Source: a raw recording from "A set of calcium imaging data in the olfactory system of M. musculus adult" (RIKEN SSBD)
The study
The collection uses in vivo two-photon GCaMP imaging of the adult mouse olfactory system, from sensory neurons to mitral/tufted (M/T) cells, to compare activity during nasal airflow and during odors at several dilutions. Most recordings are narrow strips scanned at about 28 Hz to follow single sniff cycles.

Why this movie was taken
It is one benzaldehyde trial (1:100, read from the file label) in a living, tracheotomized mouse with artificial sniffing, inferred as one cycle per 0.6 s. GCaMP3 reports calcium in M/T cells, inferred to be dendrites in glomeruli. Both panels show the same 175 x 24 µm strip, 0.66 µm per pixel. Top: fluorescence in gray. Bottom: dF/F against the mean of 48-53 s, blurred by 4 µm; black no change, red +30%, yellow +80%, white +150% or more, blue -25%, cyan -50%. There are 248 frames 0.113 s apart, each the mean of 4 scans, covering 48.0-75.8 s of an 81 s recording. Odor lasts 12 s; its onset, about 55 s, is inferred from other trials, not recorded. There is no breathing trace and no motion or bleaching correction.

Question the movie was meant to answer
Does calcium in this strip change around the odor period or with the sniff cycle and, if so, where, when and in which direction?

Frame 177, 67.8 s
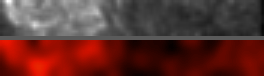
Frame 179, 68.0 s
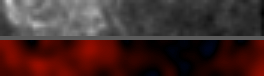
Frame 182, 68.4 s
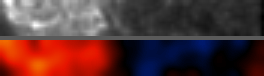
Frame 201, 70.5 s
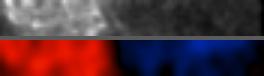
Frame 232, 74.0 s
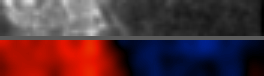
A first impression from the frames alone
A glomerulus suppressed during odor switches to a non-adapting, sniff-pulsing plateau that outlasts the odor by at least eight seconds. The M/T tufts sit 10-12% below baseline during most of the inferred odor period. They then rise to about 23% above baseline at 67.7 s, 30% at 68.4 s and 40% at 68.9 s, so the state builds over about three sniffs. Peaks are still about 42% at 75.5 s, with troughs of about 26-27%. A simple rebound or slow indicator decay should fade, but this does not. The notes report that the rise recurs in repeat trials. Candidates are prolonged odor-off input, lasting release from inhibition, or persistent firing of the M/T cells. The frames cannot separate them.

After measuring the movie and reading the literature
Silenced smell glomerulus rebounds after odor ends
In all four benzaldehyde trials of one imaging field, a mouse smell-processing unit that was dimmed early in the odor became about 30-45% brighter than before once the odor stopped, pulsing about 1.6-1.9 times more strongly with each artificial sniff for at least eight seconds, while its odor-excited neighbor fell below its own starting level.

The controls that would settle this could not be run: the dataset offers no air-only trial, other odor, other field or calcium-independent channel. What follows is four trials of one field.

Two neighboring domains, presumably mitral/tufted glomeruli, respond to benzaldehyde in opposite ways. The right one is strongly excited from about 55 s until its signal collapses near 67.4 s. The left one dims by about 8-11% and loses most of its sniff pulsing. When the right one collapses, the left rises over about three sniffs to +30% (peaks +44%) and stays there to the end of the movie, about eight seconds. The first reader's numbers hold, and the rise appears in 4 of 4 trials.

Two qualifications follow from the repeats. The plateau is flat only in trial 22; the other three sag to 75-83% of peak by 75 s, so a slowly fading rebound is not excluded. In trials 24 and 25 the left glomerulus climbs above baseline at 61.3 and 65.1 s, while the neighbor is still driven. Suppression can thus weaken during odor.

Sniff pulsing gives a further clue. In the gray panel the left pulses 1.55-1.88 times more strongly after odor than before, and the right at only 0.05-0.08 of its earlier strength, in 4 of 4 trials. Color gave about twofold, but its table is imperfectly inverted, so gray is preferred. The left phase is close to its pre-odor value, though frequency uncertainty allows up to about 45 degrees. This looks more like the clean-air response at higher gain than a new rhythm.

Could processing or optics do this? Display blur, averaging and baseline choice cannot make neighbors change in opposite directions. Left mean and amplitude rise by similar factors, as focus drift would also produce, and fine contrast briefly rises. But brightness scaling cannot abolish pulsing in the right domain at 84-91% of its mean. Focus is unlikely, not disproved.

The best explanation is an OFF rebound of a suppressed glomerulus. Whether suppression acts in the bulb or on sensory neurons is untested, and residual odor remains possible. The neighbor is not shown to cause anything.

This is a known kind of event: mouse mitral/tufted glomeruli show OFF responses that mirror ON responses, including rebound after suppression, with long-lasting odor information (PMC13066794); juxtaglomerular neurons also rebound (PMC3578271). What I did not find is the opposite change in clean-air pulsing. The likely source, Iwata et al. 2017, was not available, and the file name suggests it may plot these trials.

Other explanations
1) Residual low-concentration benzaldehyde exciting the left glomerulus: fits sniff-locking and the sag in 3/4. Against: the strongly responding neighbor is below baseline and nearly unpulsed. But a desensitized neighbor and a more sensitive left receptor would escape this. About 0.15.
2) Sensory-neuron inhibition followed by rebound, upstream of M/T cells: fits loss and return of air pulsing. Needs sensory-axon imaging. About 0.25.
3) Self-sustained M/T firing: the plateau remains sniff-pulsed, so ongoing input at least shapes it. About 0.08 as main cause.
4) Focus shift, motion, bleaching, display: left mean and amplitude rise by similar factors, as a focus change would also do, so amplitude growth is not evidence against it, and the transient rise in fine contrast is compatible with it. Against: right-domain pulsing collapses to 0.05-0.08 at mean 0.84-0.91, and left pulsing collapses during odor at mean 0.85-0.91 in 3/4; scaling of brightness cannot do either. Edge position is stable and build-up is tied to odor end. Bleaching cannot brighten. About 0.05; not excluded without a reference channel.
5) Event tied to recording time: no air-only trials. Timing follows the neighbor's fall within about 0.6 s in 3/4 (trial 24 rises earlier). About 0.03.

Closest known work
Nearest, PMC13066794 (opened): M/T dendrite imaging in mouse glomeruli; ON and OFF responses anticorrelated, with suppression of OFF-responding glomeruli during odor, 'rebound excitation of glomeruli after suppression during odor presentations', and odor information lasting through the 50-55 s interval. Same: compartment, inverted ON/OFF pair, long duration, proposed release of inhibition. Differs: GCaMP6f, 5 s odors, other odors, no sniff-phase analysis in the passages read. What is left as new is only the change of clean-air sniff pulsing in two neighbors.
PMC3578271 (opened): juxtaglomerular OFF cells whose latency follows odor duration; rebound firing above prestimulus rate in 4/7 inhibited neurons; cell bodies.
PMC4219419 (opened): occasional mitral OFF responses, none in almost 1000 tufted-odor pairs; cell bodies.
PMC6397952 (opened): M/T cells selective for concentration decrements; spikes, single-sniff scale.
PMC7335155 (opened): antagonism in sensory neurons; supports plausibility of rival 2 only.
PMC13116878 (abstract only): basal glomerular activity partly driven by airflow-evoked sensory spiking.

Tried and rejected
'Twofold amplitude' from the color panel: rejected after calibration against gray. 'Same phase within 20 degrees': loosened to about 45. 'Amplitude growth excludes a focus change': withdrawn, since mean and amplitude scale alike. 'Non-adapting' and 'suppressed until odor end' as general properties: rejected (3/4 sag, 2/4 recover early). Saturation, in-plane drift: do not account for it. Indicator decay: signal rises and is maintained. Locating the source paper in PMC: failed.

